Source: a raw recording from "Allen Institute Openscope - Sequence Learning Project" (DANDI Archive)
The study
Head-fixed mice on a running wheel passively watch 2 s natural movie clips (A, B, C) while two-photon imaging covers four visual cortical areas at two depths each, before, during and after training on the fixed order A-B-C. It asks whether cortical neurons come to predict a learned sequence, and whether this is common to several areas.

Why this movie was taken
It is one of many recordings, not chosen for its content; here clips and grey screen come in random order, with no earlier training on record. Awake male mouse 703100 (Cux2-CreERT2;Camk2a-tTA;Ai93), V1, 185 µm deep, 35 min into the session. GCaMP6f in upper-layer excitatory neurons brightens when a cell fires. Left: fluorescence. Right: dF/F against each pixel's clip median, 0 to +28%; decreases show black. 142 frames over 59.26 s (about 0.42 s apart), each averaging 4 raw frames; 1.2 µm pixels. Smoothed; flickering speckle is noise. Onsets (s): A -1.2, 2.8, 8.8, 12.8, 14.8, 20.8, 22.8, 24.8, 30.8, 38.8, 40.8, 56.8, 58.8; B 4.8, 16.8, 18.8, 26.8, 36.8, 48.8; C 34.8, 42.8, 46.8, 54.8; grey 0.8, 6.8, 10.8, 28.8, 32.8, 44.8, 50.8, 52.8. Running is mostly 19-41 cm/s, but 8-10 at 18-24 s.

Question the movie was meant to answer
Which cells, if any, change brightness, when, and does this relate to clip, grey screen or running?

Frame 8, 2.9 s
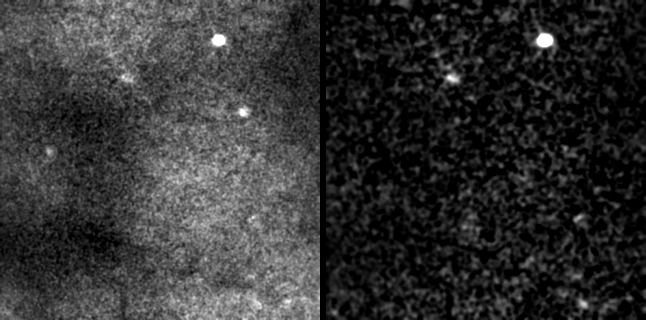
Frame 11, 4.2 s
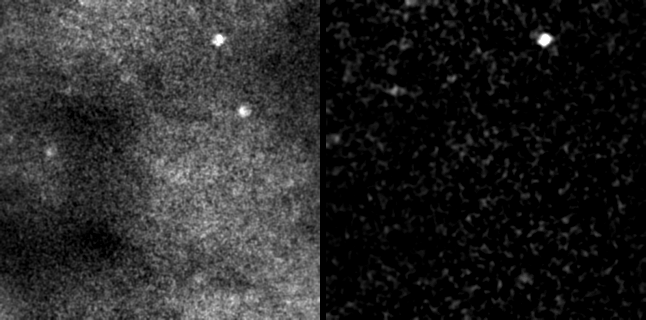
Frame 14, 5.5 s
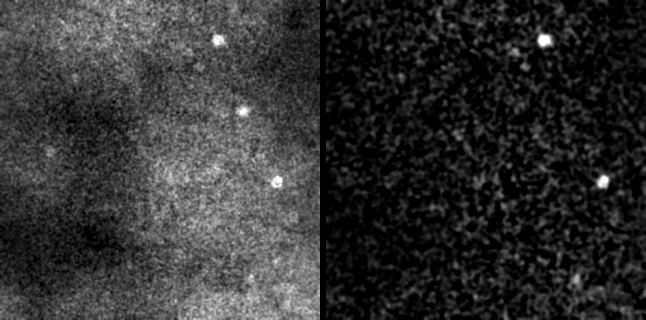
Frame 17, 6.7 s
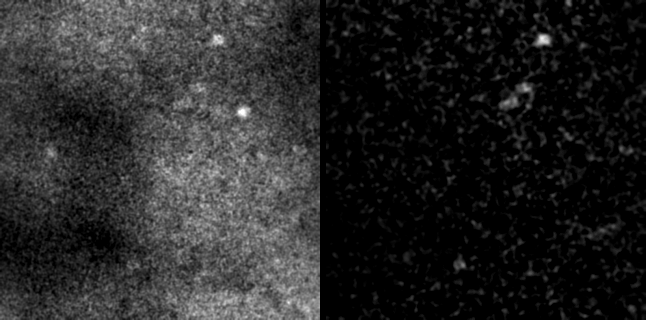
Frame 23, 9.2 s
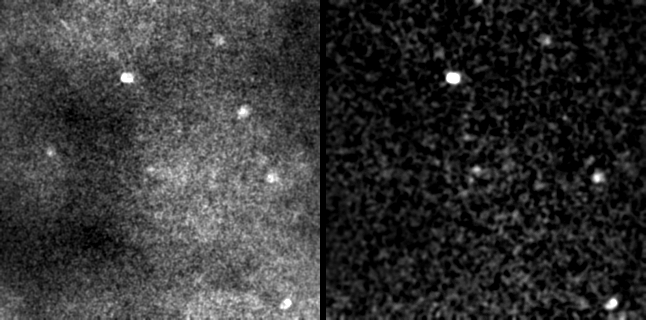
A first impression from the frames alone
The clip-A neuron may depend on what came before: it failed whenever A followed a different clip. Using the notes' scoring, this cell answered all 4 A presentations that followed grey (2.8, 8.8, 12.8, 30.8 s) and 4 of 5 that followed another A (14.8, 22.8, 24.8, 58.8 s; miss at 40.8 s). It answered none of the 3 that followed B or C (20.8, 38.8, 56.8 s). The right-side partner shows a weaker version, 7 of 9 against 1 of 3. Only the 20.8 s miss coincides with slow running, so running cannot explain the other two. If all 12 trials were exchangeable, three misses falling there by chance would have probability of about 0.02, but the split was chosen after seeing the data. Inference: the preceding clip may leave inhibition, adaptation or a network state that suppresses A's early response, making apparent unreliability partly history dependence. This matters for a sequence study, because history effects before training could mimic learned-order effects.

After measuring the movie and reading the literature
Clip-A neuron's skipped responses: history effect not shown
One mouse visual-cortex cell answered movie clip A strongly after a grey screen but weakly once and not at all twice in the three times A followed a different clip, a pattern that so few trials cannot separate from drift in the cell's responsiveness and that did not repeat in four other recordings.

Does a V1 cell's answer to a natural clip depend on the clip before? The count is one cell in one movie: responses in 4/4 A trials after grey, 4/5 after A and 1/3 after B or C. The deciding test, the whole random-order block with pupil and eye position, could not be run. The test that could, repetition, came out against a general rule: 0 of 4 other random-order movies.

The cell is real and clip-A selective. Its best responses reach 34-42% within the first second of A, and its window mean never exceeds 2% at 17 other onsets. Focus is stable. The 20.8 s trial, scored as a miss, is a weak response above every non-A onset in all 12 ROI settings. Counting it moves the exact probability from 0.018 to 0.127. Display clipping can only understate strong responses, and frame averaging cannot hide one. The short excerpt, however, creates the main problem.

That problem is order. Every A after grey came before 31 s; two of three A after B/C came after 35 s; and an A-preceded trial at 40.8 s fails between them. Predecessor, grey and early/late models predict held-out trials about equally, and stratifying by early/late gives p = 0.063.

Some evidence favours the reader. B/C stays lower after linear detrending in the main cell (0.036) and partner (0.032). The rest of the field also dips on the three trials (p = 0.018), with little time trend. These tests share three trials, so they are not independent support for a rule; one brief state change per trial would do the same.

Against the rule, the partner answers A after B at 38.8 s and is largest at 40.8 s, when the main cell is silent. Pooled over 12 B/C-preceded trials in four movies, the difference is -0.03 of the mean (p = 0.40); a one-third reduction would have been detected in three of the four. In a later session of the same V1 field, the putative partner answers A after C in 8 of 10, with the caveats of inferred identity and training. The main cell could not be followed.

Contrast adaptation fits the main cell (grey-preceded A largest, p = 0.01), but neither the rest of this field nor the other movies show a grey advantage.

What is seen is a variable response; its cause is untested. Gain variation within this cell is the simplest account. Preceding-stimulus effects in mouse V1 (PMC9981605) and gain-variable movie responses (PMC8397750) are known. No source paper was found. What remains is a caution: sequence studies should balance predecessor against time.

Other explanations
1. Predecessor-specific suppression (the reader's claim), about 12%. For: main 0.014, partner 0.027, rest of field 0.018, all on the same three trials. Against: post-hoc; a weak response at 20.8 s; p=0.063 stratified by time; failure after A at 40.8 s; partner responds at 38.8 s after B; 0/4 movies, including LM of the same mouse and session, where the strongest A cell answers 5/5 after B/C at 42 versus 26 otherwise. In the later V1 session the registered partner site answers A-after-C in 8/10; same-cell identity is inferred and the mouse was by then trained. 
2. Non-specific contrast adaptation (grey rests, any clip fatigues), about 15%. For: main grey 36% versus 12%, p=0.01; lowest AICc 64.1, next 65.5. Against: 41.6% at 14.8 s directly after A; detrended 0.077; the rest of this field shows no grey benefit (ratio 0.99); elsewhere grey/non-grey is 0.71, 1.12, 0.93, 0.48, never significant. I lowered it for this. 
3. A brief network, arousal or eye-position change on the failed trials: untested, may underlie the best explanation; would fit the shared field dip. 
4. Running alone, about 3%: slow at 20.8 s only; the other failures at 26-33 cm/s. 
5. Motion, focus, bleaching or neuropil subtraction, <3%. 
6. Raised baseline from the previous clip: rejected, pre-A baselines -3.7, -2.3, -1.1%.

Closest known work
Nearest: PMC9981605 (opened in passages). Two-photon GCaMP6f in mouse V1; the preceding stimulus reduces the next response (adaptation) and expectation also acts. Same: dependence on the preceding stimulus in V1. Differs: gratings, many trials. Left as new if true: suppression of a natural clip by a different clip but not by itself; not established here. 
PMC8397750 (opened in passages): V1 movie responses are brief episodes with stable timing and variable gain, with high trial-to-trial variability. Same: clip-locked response of changing gain. Differs: emphasis on weeks; predecessor not tested in the passages read. 
PMC3789212 (opened, introduction and part of methods): contrast adaptation in anaesthetised mouse V1, strongest when the adaptor matches the cell's preference; predicts most suppression after A itself, opposite to the claim. 
PMC5298877 (opened, abstract passage only returned): cells that adapted under anaesthesia kept or increased activity in awake naive mice. 
PMC8295255 (opened in passages): adaptation and history with movies in rat visual areas; not a predecessor-clip test in those passages. 
PMC10849505 (not opened; abstract in search): multi-day sequence learning in V1 layer 2/3, about timing.

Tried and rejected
Whole-field brightness rise at A by predecessor: lower after B/C here (11.6, 11.4, 5.1; grey 10.6-25.1; A 11.1-20.8), a result in the claim's direction, and likewise lower in two others (other6, other2) and mixed elsewhere; set aside because its baseline contains the decay of the previous clip. 
Average of the 4 A-selective ROIs of the main movie: B/C lower, p=0.012, but it includes the discovery cells; the other two give 0.22 and 0.45. 
B and C scores by predecessor: no general rule. Here B after a different clip was higher than B after B (one trial only); in LM it was lower (0.18 versus 0.27, p=0.014, one of several uncorrected tests). 
Tracking to the training session: the field registers (correlation 0.59, next best orientation 0.11; local shift -7,+3). At the main site the tuning is C (peak at 122,77), so same-cell identity is not accepted. The partner site peaks for A at 265,182, one pixel from prediction. 
My first report said 20.8 s beat all non-A onsets in 9 settings; that had not been computed. It is all 12.

